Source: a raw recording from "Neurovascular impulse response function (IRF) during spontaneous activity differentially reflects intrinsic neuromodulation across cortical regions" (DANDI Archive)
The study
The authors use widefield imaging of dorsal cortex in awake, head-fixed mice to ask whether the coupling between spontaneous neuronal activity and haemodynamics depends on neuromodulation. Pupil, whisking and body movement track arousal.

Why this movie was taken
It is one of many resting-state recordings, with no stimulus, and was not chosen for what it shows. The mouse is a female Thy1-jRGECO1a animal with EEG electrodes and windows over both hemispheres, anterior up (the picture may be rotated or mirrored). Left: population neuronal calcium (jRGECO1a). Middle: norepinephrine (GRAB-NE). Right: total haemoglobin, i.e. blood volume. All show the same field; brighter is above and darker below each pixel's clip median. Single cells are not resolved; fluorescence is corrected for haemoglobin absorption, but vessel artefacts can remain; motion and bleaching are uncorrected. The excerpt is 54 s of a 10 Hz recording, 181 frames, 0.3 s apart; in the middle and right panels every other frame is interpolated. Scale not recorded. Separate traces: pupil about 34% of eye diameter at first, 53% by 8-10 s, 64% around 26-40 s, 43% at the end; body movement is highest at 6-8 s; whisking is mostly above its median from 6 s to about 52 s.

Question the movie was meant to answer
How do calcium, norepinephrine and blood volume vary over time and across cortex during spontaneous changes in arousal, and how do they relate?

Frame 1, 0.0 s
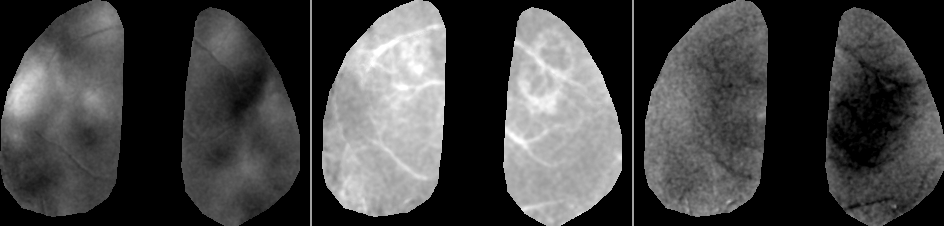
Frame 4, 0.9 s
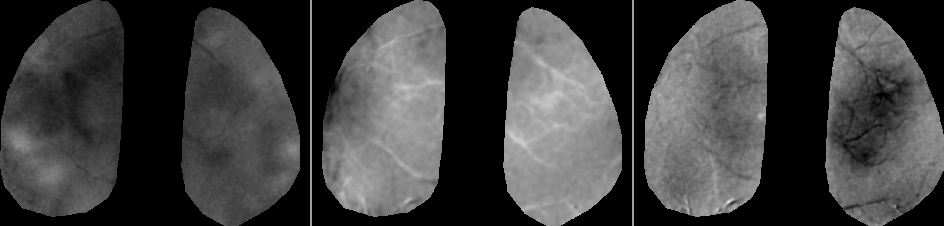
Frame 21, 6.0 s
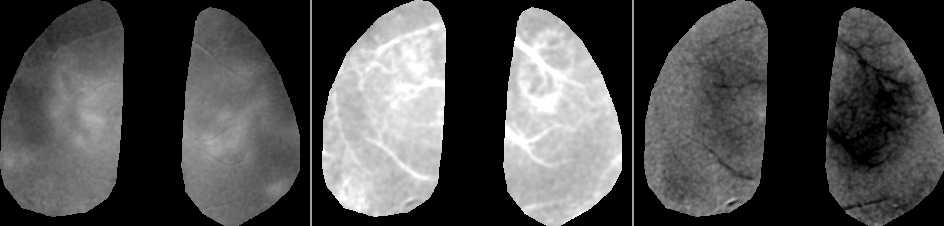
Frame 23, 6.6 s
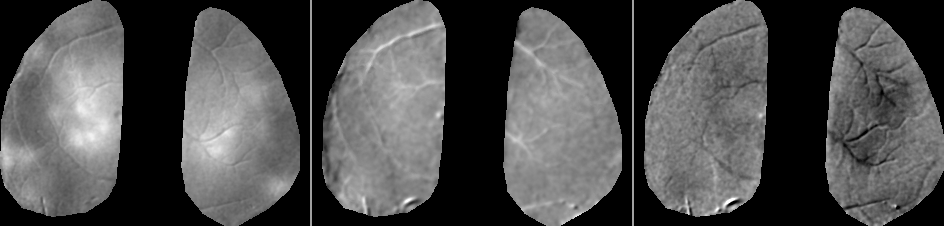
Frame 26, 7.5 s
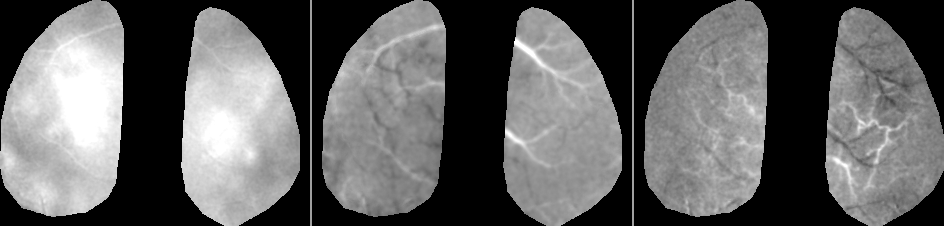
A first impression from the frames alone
Fixed anterior rings reverse sign with arousal and have no matching ring in blood volume. Seen: loops or rings in the second hemisphere are brighter than their surroundings at 0, 6.0, 40.8, 43.2, 46.2 and 52.2 s (almost a double loop at 52.2 s). The same structure is darker than its surroundings from about 13.8 to 25.2 s. The first hemisphere has a partner patch, with a darker core at 40.8 s. The haemoglobin panel shows no such ring. Inference: this could be an annulus of high sensor expression around a viral injection site, if the sensor was injected there, which the background does not say. Absorption scales sensor light and background light by the same fraction, so it should not single out high-expression tissue after normalisation. A sensor-rich ring would therefore carry some sensor-dependent change, and that change would be low with a wide pupil and high with a narrow one, opposite to the usual expectation. A local capillary or venous loop, sensor pH sensitivity or bleaching could also explain it. The notes mention anterior dominance but not the rings, their sign reversal or their use as an internal control.

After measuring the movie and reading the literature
Glowing rings in norepinephrine signal track blood volume
In three of three recordings of one mouse, ring-shaped patches at the front of the cortex brighten in the norepinephrine-sensor channel when local blood volume falls, with no consistent link to pupil size, so they are probably leftover blood absorption, though the raw images that would settle this were not available.

The tests that would decide the cause could not be run: raw fluorescence and reflectance images, separate oxy- and deoxyhaemoglobin, and injection records were not available. The mutant-sensor mouse, the one control at hand, shows only a faint arc with the opposite slope on blood volume, not the ring.

The rings themselves are real. Two adjoining loops in the second hemisphere and a patch in the first are plain in the frames and in the map of fine GRAB variation, with no matching ring in blood volume or calcium. Ring minus nearby tissue swings from -1.84 to +1.22%.

The arousal reading is not supported. In this clip arousal and blood volume change together. In three of three recordings of this mouse, ring minus surround opposes local blood volume (r = -0.80, -0.88, -0.94) with slopes of -0.6 to -0.7 % per uM. Pupil correlations are 0.24, -0.49 and 0.09, none better than circularly shifted data. The blood relation peaks at zero lag in all three, though sharply in only one and broadly in the main movie. The simplest inference is that the haemoglobin correction removes too little in the ring, because sensor depth or background dilution differs. That mechanism is untested. An absent ring in blood volume does not rule it out.

Several measurements go the other way. In the main movie the ring follows the surrounding GRAB signal (r = 0.96) more closely than blood volume, and surround alone explains 93% of its variance, against 46% and 63% in the other two recordings. Adding it improves the blood model in all three. Some sensor contribution therefore remains possible, and I put the blood explanation at about 70%. In one recording the ring signal is close to noise.

The rings are fixed only within a recording. With vessels aligned, the lower ring's radius is 23.5, 19.5 and 12 pixels in three recordings, halves agreeing within 1.5 pixels. A fixed vascular loop should not do that. The upper ring differs in another order, and session dates are missing, so growth or shrinkage cannot be claimed. A second mouse has similar but less ring-like patches, judged by eye; a third has none.

The source paper was not found; its abstract does not mention rings. The nearest paper opened, PMC12119086, already shows that widefield GRAB-NE signals can resemble GFP and that blood occlusion varies over cortex. What is left as new is the ring shape and its differing radius, in one mouse. The practical lesson is limited to this animal: check its anterior GRAB signal against blood volume pixel by pixel.

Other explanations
1. Sensor-dependent change in an annulus of high expression: about 15%. For: ring amplifies the surround (slopes 1.35, 1.53, 1.59), tracks surround GRAB more tightly than HbT in the main movie, no matching ring in the mutant mouse. Against: in the other two recordings HbT is the better predictor; no consistent pupil sign; a norepinephrine effect on vessels should lead by about a second (established knowledge), whereas the relation peaks at zero lag.
2. Window optics or axial motion changing with brain volume: about 8%. For: radius differs by recording; zero lag. Against: no ring in calcium or HbT; by my rough estimate 1% at 525 nm would read as about 2 uM, while ring-minus-surround HbT s.d. is 0.10-0.16 uM.
3. Fixed capillary, venous or dural loop: about 4%. Against: no HbT ring, and radius differs while vessels register.
4. Bleaching, drift, clipping: about 3%. Against: repeated reversals in 16137890, stable split halves.
Virus deposits as the ring's origin fit 1 or the best explanation but are untested. PMC11177117 used neonatal sinus delivery for GRAB-ACh, which would not be expected to leave local deposits; delivery here is unknown.

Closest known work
Nearest: PMC12119086 (passages opened). Same: widefield GRAB-NE1m responses resembled GFP responses, and haemodynamic occlusion varied over cortex and depth. Differs: no annuli in the passages read. Left as new: ring shape, and a radius that differs between recordings of one mouse.
PMC11177117 (passages opened): a similar imaging system with pathlength-based correction of green fluorescence; no residual rings in passages read.
PMC7647397 (passages opened): simulation; collected fluorescence depends on expression depth and scattering. Supports, does not show, uneven contamination.
PMC12661347 (not opened, opening seen): neonatal AAV delivery.

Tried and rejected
Could the display have made it? Global contrast, per-pixel median subtraction, smoothing and cropping cannot draw a local ring, but median subtraction hides its static brightness, so expression could not be judged. Sampling at 0.6 s can alias pulsation; half of the GRAB and HbT frames are interpolated, so lags and differences used real samples only, while a check correlations used all frames. The authors' haemoglobin correction is itself the suspected source. 54-s excerpts hold few arousal changes.
Whisking: r=-0.78 in main, -0.11 and 0.15 elsewhere, so not consistent. Ring-minus-surround HbT predicts poorly (-0.18, -0.66, -0.03); the relation is to regional HbT. Ring maps agree weakly across recordings (r=0.41, 0.22, -0.10). The first radial profile gave ambiguous upper-ring peaks and was replaced by sector peaks of the slope map. Growth or shrinkage of both rings: rejected, only the lower is monotonic in file number and dates are missing.

